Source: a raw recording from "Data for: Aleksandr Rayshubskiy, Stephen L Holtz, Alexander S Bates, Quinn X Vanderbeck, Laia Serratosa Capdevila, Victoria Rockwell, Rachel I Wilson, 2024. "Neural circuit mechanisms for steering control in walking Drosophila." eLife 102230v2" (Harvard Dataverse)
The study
The paper concerns neural circuits for steering in walking Drosophila. This part of the deposit holds 177 two-photon trials of the central complex from four experimental and four control flies, apparently made to perturb the heading compass by puffing (presumably) ATP to activate P-EN1 neurons; controls seem to lack the P-EN1 driver.

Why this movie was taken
It is one routine trial. From file labels, GCaMP6f (calcium indicator) is inferred in E-PG compass neurons and the ATP-gated channel P2X2 in P-EN1 neurons; the fly is probably tethered on a ball. Top: green is channel 1 (inferred GCaMP6f), magenta the red detector (source unknown). Bottom: green dF/F of the same field, black-red-yellow-white for 0 to 4.1, relative to each pixel's 20th percentile. 250 frames, 0.2421 s each, 60.5 s. Inferred puffs at 2.4, 12.0, 21.4, 32.1, 40.3 and 50.3 s; substance, dose and site are not recorded. Each frame averages 3 volumes of 16 planes, so depths overlap. Smoothed, no motion correction: brain movement can change dF/F. Neuropil unnamed, orientation and scale unknown, walking not shown.

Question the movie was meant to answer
Does calcium activity in the labelled neurons change in strength or position over the trial, and does any change relate to the puff times?

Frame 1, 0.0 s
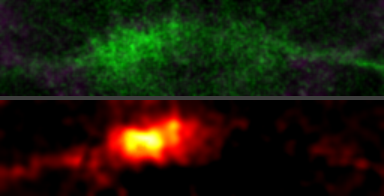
The compass neurons hold one strong, localized peak of calcium activity before any puff, consistent with a heading "bump". The inferred GCaMP6f signal is concentrated on one side of the neuropil's midpoint, with dF/F near the top of the scale at its core. It falls off gradually toward the middle, while most of the opposite half stays near its own low baseline. A weaker rise lies farther out on that side, and another follows the thin process on the active side.

In other work, E-PG neurons tile the ellipsoid body and send axons to the protocerebral bridge, and their population activity encodes heading. Recurrent excitation and broad inhibition keep the peak compact. P-EN1 neurons carry turning signals and feed back with an offset onto E-PGs, pushing the peak around as the fly turns. One heading normally gives one bump in the ellipsoid body but a peak in each half of the bridge; overlapping depths leave the neuropil here uncertain.

If P-EN1 cells carry P2X2, puffed ATP should open this cation channel, depolarize them and drive the compass out of its current position. Such jumps must be separated from shifts due to the fly's own turning, which is not shown.

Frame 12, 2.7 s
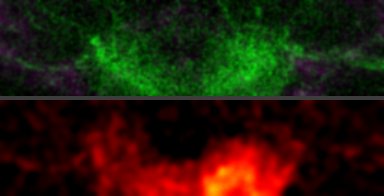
The compass peak leaves its original side and re-forms on the opposite side of the neuropil between 2.2 and 2.7 s, bracketing the inferred 2.4 s puff. Before that, it had moved from the upper arc to the flank by 0.5 s, without a puff, then stayed put, weakening after 1.5 s. At 2.7 s the old site has fallen to a faint remnant while the far side has risen strongly, with weaker activity joining them along the lower arc around a quiet center. This ring-like layout favors the ellipsoid body.

The reciprocal fall and rise, with the thin processes roughly in place, argue against brain movement alone. P2X2-driven P-EN1 cells probably excited E-PGs at a new position, while shared inhibition suppressed the old peak. The lower-arc signal could be a fast sweep's trail or lingering GCaMP calcium. One puff cannot rule out a turn, especially as the peak had already shifted unprompted.

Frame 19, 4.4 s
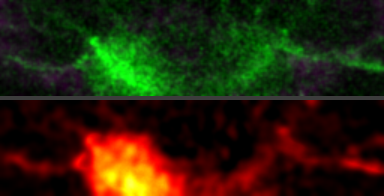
The displaced compass peak first grows, then returns to its original side within about 2 s of the inferred puff. From 2.7 to 3.4 s the E-PG neurons on the far flank drive dF/F beyond the scale top, and the connected thin processes brighten, as expected if strongly active cells load their neurites with calcium. Activity then fades there and extends along the lower arc by 3.9 s. Two lobes of similar strength flank the midpoint at 4.1 s, and by 4.4 s the original flank dominates while the far one is nearly quiet.

The spread along the lower arc suggests a fast sweep through neighbouring E-PGs; the two lobes may reflect competition, or averaging plus slow GCaMP decay. The P2X2 drive probably waned, letting visual input reset the compass, or the fly turned back: in other work, flies often turn back toward their goal after a jump of their visual world, which the brain treats as a change of heading (PMC10881397). Without walking data, these remain unresolved.

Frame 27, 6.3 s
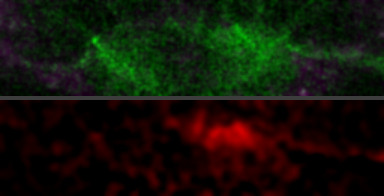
The compass peak briefly strengthens on its original flank, then collapses, and a much weaker one appears across the ring with no inferred puff nearby. The E-PG signal on that flank is highest at 4.6 s, fades through 5.6 s and is barely above baseline by 6.1 s, when faint activity is scattered over both flanks and the lower arc. At 6.3 s the upper arc of the opposite side holds the only clear rise, at about a quarter of the scale. The thin process beside the old flank stays bright through 5.6 s as the nearby arbor dims, probably because its calcium clears more slowly.

In other work, E-PG peak amplitude rises and falls with the fly's movement, so the collapse may mean the fly slowed, with the weak peak then free to re-form or be carried elsewhere by a turn. Waning P-EN1 drive could also contribute. This unprompted relocation weakens the case that the 2.4 s jump was puff-driven.

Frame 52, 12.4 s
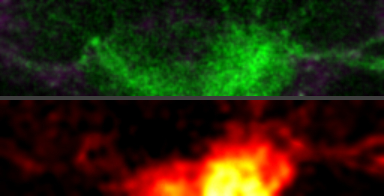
The compass network goes nearly quiet for about four seconds, rebuilds a moderate peak on its original flank, then switches to a very strong one on the far flank and lower arc right after the inferred 12.0 s puff. The weak peak on the upper far side first strengthens to about two-fifths of the scale, slides down that flank by 6.8 s and gives way to a faint one on the original flank at 7.0 s. That fades through the lower arc and is almost lost at 9.2 s. This fits low drive, perhaps in a fly walking little, although the arc is cut off by the field edge and could hide a peak. The original flank then recovers without a puff, to nearly half the scale at 10.9 s and, after a dip, about half at 11.9 s. By 12.1 s two moderate lobes flank the midpoint, and by 12.4 s the far flank is near the scale top, with a weaker arm along the original side of the lower arc.

This repeats the shift seen at 2.4 s, partly restoring the case for puff-driven relocation. If P2X2 excites the same P-EN1 cells each time, they probably push E-PGs toward a similar place, and inhibition silences the old one. The lower-arc arm brightens as the upper flank empties, so it looks more like a broadened peak than leftover calcium. A rapid turn, or the onset of walking, remains possible.

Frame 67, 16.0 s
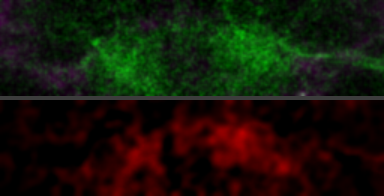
The compass peak slides into the lower arc, then reverses, climbs the far flank and collapses, so this puff response does not end like the first. At 13.1 s the strongest E-PG activity lies against the cut-off lower edge, so its true center may be hidden. It weakens by 13.6 s, withdraws to the far flank by 14.1 s, and forms a compact peak that reaches the upper flank by 15.6 s. By 16.0 s only weak activity remains on both flanks, joined faintly along the upper arc.

The processes that light up also change: a short one beside the far flank and one on the original side at 13.1 to 13.6 s, then a long one on the far side at 14.8 to 15.6 s. This fits different E-PGs taking over, more than GCaMP decay in one group, though some brain movement is possible. P2X2 drive had probably waned, leaving turning or visual input to move the peak. The collapse resembles that at 6.1 s and may reflect slowing or another relocation.

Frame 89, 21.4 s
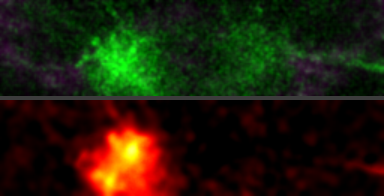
The compass network regains a strong heading peak on the original flank, after several weak starts that began well before the third inferred puff. E-PG activity returns there at 16.3 s, reaches over a third of the scale at 16.5 s, persists with the adjoining lower arc to 17.5 s and fades by 17.7 s. A faint peak then visits the upper far side at 18.0 to 18.2 s, and both sides glow weakly at 18.5 s before a compact peak re-forms on the original flank at 18.7 s. By 19.7 s only a faint trace remains along the upper arc. The peak returns at 20.2 to 20.4 s, then climbs to nearly four-fifths of the scale by 21.4 s while the far flank stays quiet.

Because it keeps coming back to nearly the same flank, the fluctuation looks mostly like changing drive, with at least one small excursion across the upper arc and back. The fly may have moved in bouts, with visual input favouring this heading; recurrent excitation probably then sharpened the peak while inhibition silenced the rest.

The 21.4 s puff coincides with this high point but cannot explain the earlier rebuilding, though it may add to the final rise. Unlike after the first two puffs, no jump to the far flank is visible yet.

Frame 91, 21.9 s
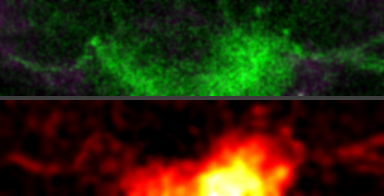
The compass peak jumps again to the far flank and lower arc, just after the third inferred puff, so the shift missing at 21.4 s was only a frame or two away. By 21.6 s E-PG activity on the original flank has dropped steeply while the far flank rises to a similar, moderate level, joined along the lower arc. By 21.9 s the far side of that arc is near the scale top and the upper original flank is almost quiet, while a weaker arm on its lower side has strengthened.

This third repeat strengthens the case for P2X2-driven relocation, since even a strong, established peak gave way within about half a second. P-EN1 input probably excited the new site while shared inhibition silenced the old one. The two lobes may be competition, or a fast lower-arc sweep blurred by frame averaging; because the original-side arm rises as the flank above it falls, GCaMP decay alone does not explain it, and the added excitation may simply be broad. All three jumps began on the original flank, so they cannot separate a fixed destination from a fixed angular offset, and a puff-evoked turn also remains possible.

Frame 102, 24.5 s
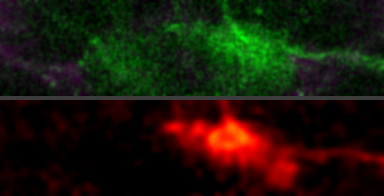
The displaced compass peak strengthens and then travels steadily around the ring, up the far flank and onto the upper arc, instead of returning the way it came. E-PG activity exceeds the dF/F scale at 22.4 s and is still saturated on the lower arc at 22.8 s. It then withdraws from the original side, fills the far flank by 23.6 s, and reaches the upper arc by 24.5 s at about half scale.

This climb repeats the one after the second puff but goes further without collapsing; only the first puff was followed by a return along the lower arc. The lit neurites change too: the original-side process fades after 22.8 s, and an upper process brightens with the upper arc, so successive E-PGs are probably taking over.

The initial surge fits lingering P2X2 drive. The slower travel could be continued P-EN1 push, a fly turn or visual correction by the other route; walking data would be needed to choose.

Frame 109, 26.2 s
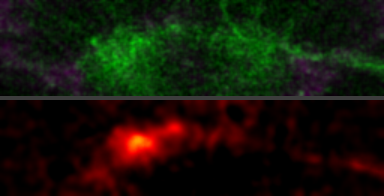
The compass peak crosses the upper arc and re-forms on its original flank, completing a full circuit of the ring within about 5 s of the third inferred puff. From 24.5 to 25.3 s the strongest E-PG activity lingers on the far side of the upper arc, while its leading edge spreads past the midpoint. By 25.8 s that site has dropped sharply and only a weak peak remains near the midpoint. Activity then appears on the upper original flank at 26.0 s and sharpens there to over half scale by 26.2 s.

The intermediate positions suggest travel through neighbouring E-PGs, but the pace was uneven: a slow broadening, then a fast, dim crossing. Moving quickly, the peak may have had little time to load each group with calcium, or drive may have dipped before recurrent excitation rebuilt it.

Returning to the pre-puff flank by the opposite route probably reflects visual correction or a corrective turn, more than P2X2 drive several seconds old. An ordinary turn remains possible.

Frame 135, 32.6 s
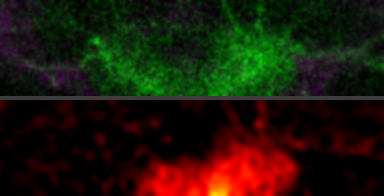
The compass peak makes a fourth move to the lower arc and far flank just after the inferred 32.1 s puff, but it also visits the upper far side with no puff nearby. After the peak returns at 26.2 s, E-PG activity fades to faint upper-arc signal by 28.4 s. A peak of about half scale then spans the upper arc and upper far flank at 29.4 s, lighting the process above it. By 30.4 s the activity is back on the original flank; it reaches about two-fifths of the scale at 30.6 to 30.9 s, dips at 31.3 to 31.6 s, and rebuilds to the same level by 31.8 to 32.1 s.

That excursion probably reflects a turn or renewed drive, showing that the network can change sides unaided. The puff-associated pattern differs: at 32.3 s both flanks are weak, and at 32.6 s activity is broad and strongest against the cut-off lower edge, as after earlier puffs. Its recurrence supports P2X2-driven P-EN1 input, which here also lifts a moderate compass signal. All four moves start from the original flank, so destination and offset remain inseparable, and a puff-evoked turn is still possible.

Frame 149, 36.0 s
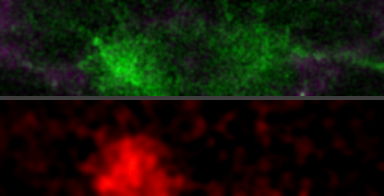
The compass peak surges after the fourth puff, swings back along the lower arc and collapses, then re-forms weakly on the far flank before switching to its original flank. E-PG activity exceeds the dF/F scale on the far side of the lower arc at 33.0 s. By 33.8 s its maximum lies on the original side of that arc, where the thin process also lights up. Only faint lower-arc signal remains at 34.3 s, so the return stalls instead of settling as it did after the first puff.

A modest far-flank peak then builds through 35.5 s, but by 36.0 s it is gone and the original flank holds a compact peak at over a third of the scale. This late switch, with no inferred puff nearby, probably reflects a turn or visual correction, with inhibition silencing the old site; its route is unclear. The early surge fits P2X2 drive better. Across puffs, the initial displacement repeats more reliably than the recovery, which probably depends on the fly's behaviour.

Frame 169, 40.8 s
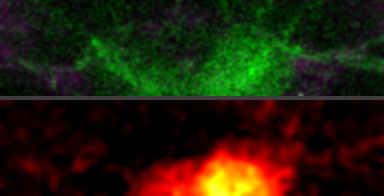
The compass peak makes a fifth jump to the lower arc and far flank just after the inferred 40.3 s puff, following a weak excursion and return with no puff nearby. E-PG activity on the original flank collapses by 36.7 s, and a dim, broad band forms over the middle of the upper arc, lasting through 38.4 s. By 39.1 s only a faint rise remains on the original flank, growing to about a third of the scale at 40.1 s. That low-amplitude wandering probably reflects a small turn and back under weak drive.

The puff response is different in kind: within 0.7 s the old flank is nearly silent and the new peak approaches the scale top, with a weaker arm toward the original side. P2X2-driven P-EN1 input probably both relocates and strengthens the E-PG peak, although a turn could contribute. Because the peak had returned first, the start again matches earlier puffs, leaving fixed destination and fixed offset unseparated.

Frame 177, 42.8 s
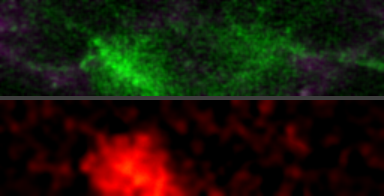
The compass peak surges after the fifth puff, then snaps back to its original flank about 2 s after the inferred stimulus. E-PG activity reaches the scale top against the cut-off lower edge at 41.1 to 41.5 s, then falls to about half scale by 42.0 s, still on the far side. By 42.5 s the original flank and its lower arc dominate, with only a faint far-side trace, and by 42.8 s the returned peak has weakened and spread up that flank.

The far-side processes brighten after the arbor, peak at 41.5 s and outlast it, in keeping with calcium loading and clearing slowly in neurites.

The slow fade followed by a quick switch suggests that P2X2 drive waned until visual input or a turn could move the peak, with inhibition silencing the old site. The weak lower-arc arm and remnant favour a return by that route. This most resembles the first puff; the fourth began similarly but stalled, while the second and third led up the far flank.

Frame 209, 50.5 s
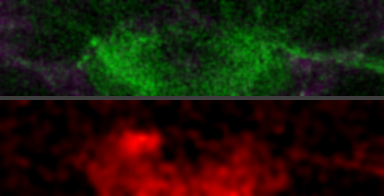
The compass network is caught early in what looks like a sixth puff response, with E-PG activity split between its old site and the lower arc. After 42.8 s the peak weakens, sharpens on the upper original flank at 43.7 s, shifts to the middle of the upper arc by 44.2 s, then surges on the original flank to about three-quarters of the scale at 44.7 to 44.9 s. It fades by 45.4 s, spreads faintly over the upper arc toward the far side at 46.2 to 46.7 s, and is nearly lost at 47.9 s. This probably reflects small turns under rising and falling drive. The peak rebuilds from 48.6 s to about two-thirds of the scale on the original flank at 49.6 s, so these strong recoveries need no fresh P2X2 drive; it has already dropped to about a third by the inferred 50.3 s puff.

At 50.5 s only a moderate remnant holds the upper original flank, while weaker activity spans the lower arc and reaches the far flank. As at 21.6 s, this may be inhibition-mediated competition as P-EN1 input arrives, or a move blurred by averaging and GCaMP decay. Displacement is not yet complete, and a turn could also start this way.

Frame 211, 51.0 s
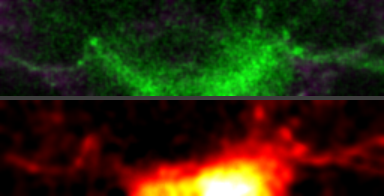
The compass network completes its sixth puff-associated move: E-PG activity on the upper original flank is nearly gone by 50.8 s, and the lower arc takes over, resolving the split state at 50.5 s. Two lobes rise there together, the far-side one already at over three-quarters of the scale. By 51.0 s they have merged into a broad band that exceeds the scale top on the far side, against the cut-off edge, with a strong arm toward the original side.

Both sides of the arc brighten at once, a stronger form of the arm seen after earlier puffs, so this looks less like a compact peak sliding through and more like strong added excitation of many E-PGs, probably from P2X2-driven P-EN1 input, with inhibition silencing the upper flank. A very fast sweep blurred by GCaMP decay could look similar. Processes on both sides also light up, as expected if E-PGs across the arc are recruited.

Displacement after all six inferred puffs makes chance turns an unlikely explanation. Puffs in two control trials, from flies that appear to lack the P-EN1 driver, gave no comparable shift, which argues against the puff alone. A turn evoked by the P-EN1 drive itself remains possible.

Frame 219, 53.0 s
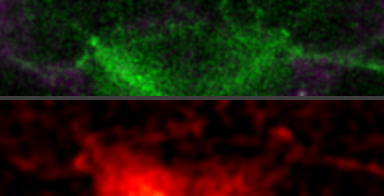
The compass network narrows its broad puff response to a single far-side peak, then abruptly returns to its original flank about 2.5 s after the inferred 50.3 s puff. E-PG activity still exceeds the dF/F scale at 51.3 s, but the original-side arm fades by 51.8 s and is nearly gone by 52.0 s. The remaining peak climbs the far flank, at over half scale at 52.2 s. By 52.7 s two weak lobes flank the midpoint, and by 53.0 s the original side dominates at about two-fifths of the scale.

The narrowing supports extra excitation that wanes, probably as P2X2 drive ends, letting inhibition restore one compact peak. The climb starts like those after the second and third puffs, but the outcome resembles the first and fifth. Visual input or a turn then probably pulled the peak back. The far-side remnant lies low on the arc, hinting at return by that route, though competition between two sites plus GCaMP decay could look similar.

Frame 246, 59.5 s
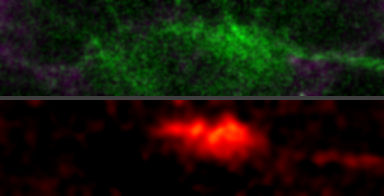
The compass network loses its heading peak again, wavers at low amplitude, and rebuilds a strong one on the upper arc about 9 s after the last inferred puff. E-PG activity on the original flank dips after 53.0 s, rebounds to nearly half scale at 53.7 s and is lost by 54.2 s. Faint activity then appears on the far flank at 54.4 to 54.7 s, and from 55.2 to 57.3 s weak signal shifts between the upper arc and the original flank, which reaches about a third of the scale at 55.6 s. This is probably weak drive with small turns. A compact peak holds the arc near the midpoint at 58.3 s, then grows to about half scale, extending toward the far side by 59.5 s. The rest of the ring is nearly silent, as expected if recurrent excitation sharpens one peak while inhibition suppresses the others.

Like the 29.4 s excursion, this probably reflects a turn or renewed walking rather than lingering P2X2 drive. Its position also differs from the early puff responses, which favour the lower arc and far flank. Across the trial, the peak therefore moves and changes strength unaided, but that early displacement recurs with all six puffs; walking data are needed to separate P-EN1 drive from a turn.

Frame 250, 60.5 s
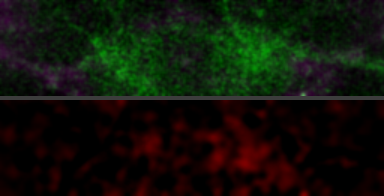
The compass network loses its peak within about half a second, ending the trial with no clear heading signal and no puff in the last ten seconds. E-PG activity on the upper arc falls from about half scale to about a third by 59.8 s, then breaks into weak patches at 60.0 s. What remains at 60.3 to 60.5 s is faint, mostly on the flank beside the long thin process, with a lesser trace opposite. The process dims too, as expected if those E-PGs stopped firing strongly and GCaMP calcium is clearing.

As the peak dies, GCaMP fluorescence evens out between the two flanks, probably because a weaker peak recruits less inhibition and suppressed E-PGs return to rest. The fly may have slowed, or the peak may be starting to move down that flank; the recording ends too soon to tell. This collapse again shows that peak strength changes without puffs, leaving the repeated early displacement as the main puff-related effect.

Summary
E-PG neurons probably form the fly's heading compass here: recurrent excitation sustains one local calcium peak, shared inhibition quiets the rest, and P-EN1 input can shift it. The ring-like layout suggests the ellipsoid body. At 0.0 s a strong peak lay on the original side of the ring. Just after each of the six inferred puffs (2.4, 12.0, 21.4, 32.1, 40.3 and 50.3 s), E-PG activity left the original flank within about half a second, surged on the lower arc and far flank to near or beyond the dF/F scale, peaked at 0.6 to 1.0 s and fell below half that peak at 1.5 to 2.1 s. Recovery varied. The peak returned in about 2 to 2.5 s after the first, fifth and sixth puffs, climbed the far flank and collapsed by 16.0 s after the second, circled the ring by 26.2 s after the third, and stalled after the fourth. Between puffs it also faded, wandered and rebuilt unaided, even to three-quarters of the scale at 44.9 s, probably with changes in walking or turning. By 60.5 s only faint activity remained.

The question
Yes for change, and yes for a link to the puffs. Calcium activity changes in both strength and position, and the early displacement follows all six inferred puffs: compare 2.2 with 2.7 s, 21.4 with 21.9 s, 40.1 with 40.8 s, and the split state at 50.5 s with 51.0 s. Later changes are less tied to puffs, since the peak also moved or collapsed without them at 6.1 to 6.3, 29.4, 47.9 and 59.5 to 60.5 s. Two other trials of this fly gave the same puff response, and a second experimental fly was displaced after each puff to a site of its own. A control fly with a moving peak showed no consistent shift after puffs; a second control showed none either, but only the upper ring was clearly in view. In-plane brain movement was under one pixel. This supports P2X2-driven P-EN1 input over a mechanical or chance effect, but a turn evoked by that drive cannot be excluded without walking data.

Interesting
First, puff responses began broadly: the original side of the lower arc rose to about a third to a half of the scale alongside the far side in all six, most at 50.8 to 51.3 s, and narrowed to one peak by 52.0 s in the sixth. Strong input may briefly outrun inhibition. Confidence is moderate, as overlapping depths and frame averaging also broaden peaks. Faster imaging of the whole ring with graded ATP doses would test it.

Second, the peak recovered by different routes after similar displacements. Corrective turns or visual input may decide the route. I am confident of the variation, less of its cause. Tracking walking and comparing darkness with a visual landmark would help.

Third, the destination looks fixed, not the angular offset. Here every puff found the peak on the original flank, which may reflect a preferred heading. In this fly's other trials, puffs that found it on the upper arc or far flank still sent it to the same far lower arc. If ATP reaches the same P-EN1 cells each time, this is expected, because each projects to a set tile of the ring (PMC9477501). Confidence is fairly high for this fly; moving the pipette along the protocerebral bridge should move the destination.

